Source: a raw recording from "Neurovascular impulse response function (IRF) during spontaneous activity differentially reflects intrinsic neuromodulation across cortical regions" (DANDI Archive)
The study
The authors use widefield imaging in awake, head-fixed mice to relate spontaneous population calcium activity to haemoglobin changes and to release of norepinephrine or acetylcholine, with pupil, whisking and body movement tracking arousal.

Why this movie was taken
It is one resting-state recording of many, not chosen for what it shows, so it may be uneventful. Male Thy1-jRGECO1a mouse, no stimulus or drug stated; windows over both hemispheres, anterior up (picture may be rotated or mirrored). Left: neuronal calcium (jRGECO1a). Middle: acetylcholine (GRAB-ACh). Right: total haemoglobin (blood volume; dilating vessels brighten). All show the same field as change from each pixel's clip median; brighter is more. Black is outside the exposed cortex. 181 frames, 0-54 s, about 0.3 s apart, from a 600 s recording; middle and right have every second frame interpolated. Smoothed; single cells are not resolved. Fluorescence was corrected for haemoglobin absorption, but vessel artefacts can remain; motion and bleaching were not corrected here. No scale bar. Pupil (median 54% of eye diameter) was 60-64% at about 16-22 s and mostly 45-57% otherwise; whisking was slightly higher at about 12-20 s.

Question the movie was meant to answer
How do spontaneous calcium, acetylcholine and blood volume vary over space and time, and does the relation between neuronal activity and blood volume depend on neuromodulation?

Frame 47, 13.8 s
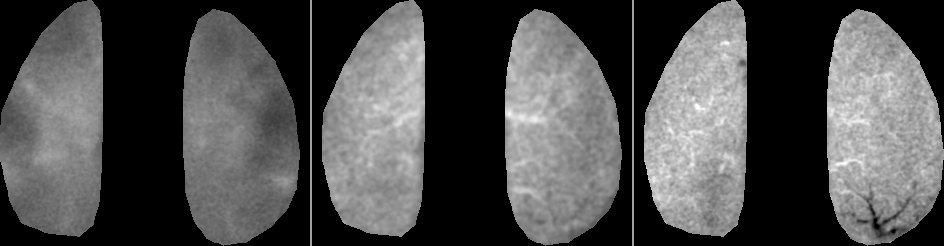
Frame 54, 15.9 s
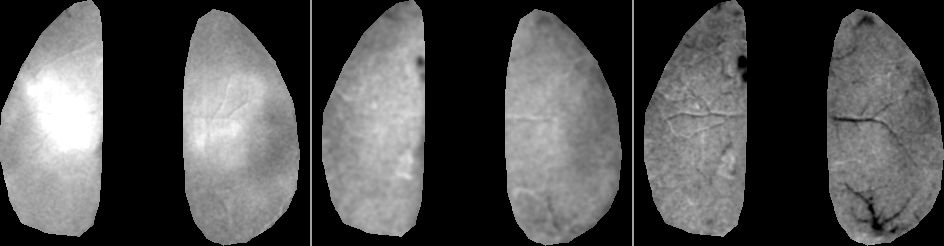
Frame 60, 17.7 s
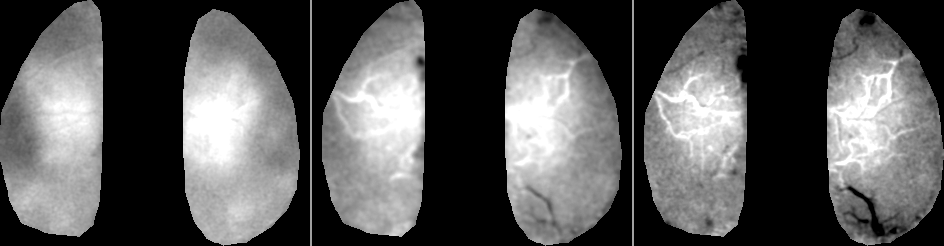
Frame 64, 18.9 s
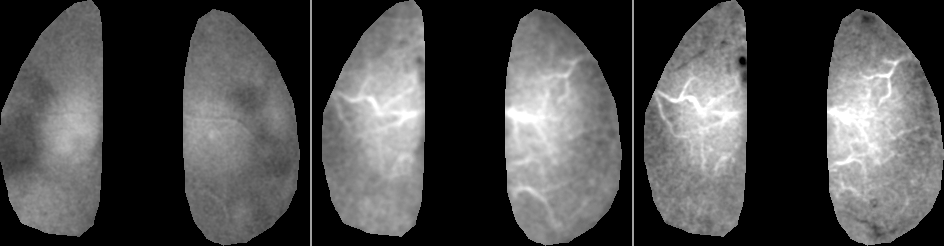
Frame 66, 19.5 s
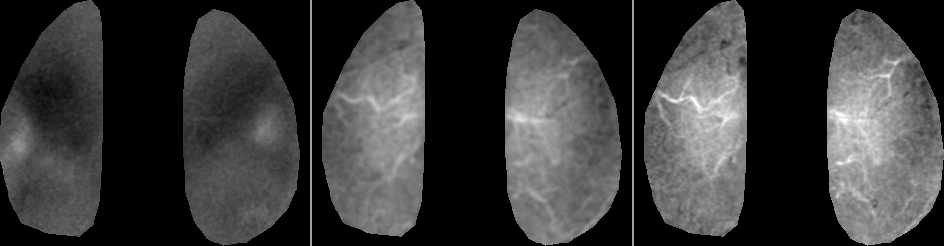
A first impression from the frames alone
Calcium-active cortex around the burst loses blood while the core fills. Seen: during pupil dilation, core vessels and tissue fill from 16.8 s, while anterior cortex stays up to 1.3 uM below its median although calcium there is raised (per notes). Blood volume began falling before the surge. Established: norepinephrine constricts vessels and local activity dilates them. Inference: a broad constriction may be overcome only where activity is strong, so coupling could change sign with activity level during arousal. Flow diversion and venous emptying are alternatives.

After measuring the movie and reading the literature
Front cortex pales during a central activity burst
During a brief arousal episode in an awake mouse, the front of the brain surface held less blood than usual for about two seconds although its calcium signal was raised, while the strongly active middle filled; this happened in only 4 of 12 bursts examined, and a similar front versus limb-area split is already published for running mice.

What speaks against comes first. Of 12 calcium bursts in six clips, 4 had anterior blood volume below the clip median on average, in 2 of 5 mice; of 8 with a dilated or dilating pupil, also 4. In the main clip 7% of equal windows are as low. The tests that would settle the cause, norepinephrine imaging, adrenergic block and full-recording averages, cannot be run here.

In this movie the observation stands. As the pupil widened, calcium surged over the middle of both hemispheres and that tissue then filled with blood, while anterior cortex and the far-lateral cortex of the second hemisphere paled. Anterior haemoglobin fell from +1.22 uM at 13.8 s to -1.10 uM at 16.2 s with its calcium about 4-5% above median; the core reached +3.16 uM at 18.0 s. It is the largest 2.4 s anterior fall in the clip, but not the deepest trough. Other troughs came with calcium near or below median, so the pairing is unusual. How active the surround was is uncertain: removing 30% of the core signal as possible light spread leaves 1.6%, removing half leaves none.

In the main movie core and surround lost blood together before the core filled, and the surround recovered as the core peaked, which argues against diversion of flow. The order is not universal: in one burst of the second recording the anterior fell while the core was rising.

The proposed sign change is not supported. Across tiles blood volume rises with calcium in a straight line, r 0.78, and within the anterior r is 0.92. In the three affected clips the intercept falls in bursts, by about 1.2-1.4 uM, but the slope also roughly doubles in two of them, so this is not a simple offset. Location matters too: at matched calcium anterior tiles lie near -0.8 uM while left posterior and left lateral tiles are positive.

Median subtraction sets the zero and interpolation blurs timing by about 0.6 s; neither makes the divergence. Small motion is not excluded.

Norepinephrine-driven constriction fits the dataset's abstract but is untested in these clips. The nearest paper opened, PMC6893036, already shows frontal cortex becoming more active while losing or not gaining blood as limb cortex fills during running; PMC11931294 shows early venous loss. What remains new is small: simultaneous maps of single bursts, and a shared early fall in some. A real event, a new instance of a known kind.

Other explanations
1. Area-specific coupling (frontal cortex not dilating, or constricting, when active), about 20% alone. For: an anterior term of -0.63 uM lifts R2 from 0.61 to 0.75 in main (-0.24, R2 0.69 to 0.70; -0.45; -0.82 elsewhere); PMC6893036. Against: far-lateral second hemisphere falls too; anterior HbT still rises with calcium across tiles (r 0.69-0.92).
2. Ordinary slow vasomotion trough coinciding with a burst, about 15%. For: usual depth, follows a global peak at 13.8 s, chance figures above; in rec_16137727 the 11 s dip also involves the core and is over by 11.7 s, with anterior calcium still 3.1%. Against: largest 2.4 s fall in the main clip; rec_16137751 window among its lowest 1%.
3. Flow diversion into the core, about 7%. For: in rec_16137727 anterior HbT fell from -0.2 to -1.2 uM at 3.6-4.8 s while core HbT rose from 0.7 to 1.1. Against: main movie and rec_16137751 (core itself -1.2 at 48.6 s), where both fall first.
4. Venous or dural emptying as the whole account, about 6%; probably true of the dark midline and tip spots and right posterior vein (PMC11931294). The loss persists with vessel-rich pixels dropped.
5. Artefact as the whole account of the HbT loss, about 7%: small motion. In rec_16137751 a dark gradient lies along the midline; anterior tiles near it read -2.56 uM and those away from it -1.56, so a loss remains but its size is untrusted.

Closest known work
Nearest: PMC6893036 (opened). Zhang et al. 2019, awake head-fixed mice: locomotion raises spiking and gamma power in both forelimb/hindlimb and frontal cortex, yet blood volume rises in limb cortex while frontal cortex shows a small decrease or no change; coupling called region-specific, with blood volume plotted against spike rate (Fig. 1j caption). Same: direction, regions, active yet losing blood. Different: locomotion averages, electrophysiology in separate mice, no pupil. Left as new: single bursts with simultaneous calcium and HbT maps, and a shared fall before core filling in some of them.
PMC11931294 (opened). Eyre et al. 2025: locomotion causes an early HbT decrease in draining veins before local HbT rises; meningeal veins decrease too. Same: early loss before filling. Different: vessels, not anterior parenchyma; no neuronal signal.
PMC8802326 (opened). Review repeating the frontal versus limb figure; links awake pupil dilation with increased blood volume, the opposite of a general loss.
Huo et al. 2014, decoupling during locomotion: seen only as a citation, not opened.
PMC11177117: abstract only; imaging method.

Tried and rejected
- Claim that arousal shifts the offset and not the slope: tested in a check, came out against, withdrawn.
- Sign flip or threshold across tiles: quadratic no better than linear (rms 0.41 vs 0.41; at most 0.63 vs 0.66 in rec_16137751). Over time, lag-0 anterior calcium and HbT correlate weakly negatively in the three affected clips (-0.09, -0.19, -0.30) and positively in the other three (0.46-0.51).
- Calcium-to-HbT kernel trained outside the event predicted +0.20 uM at 16.2 s (observed -1.21), but training R2 was 0.19 and it missed the core, so weak evidence.
- First far-lateral ROI was empty; replaced by tiles.
- Calcium light spread could not be separated from true surround activity.
- GRAB-ACh shows vessel patterns and was not used as evidence.

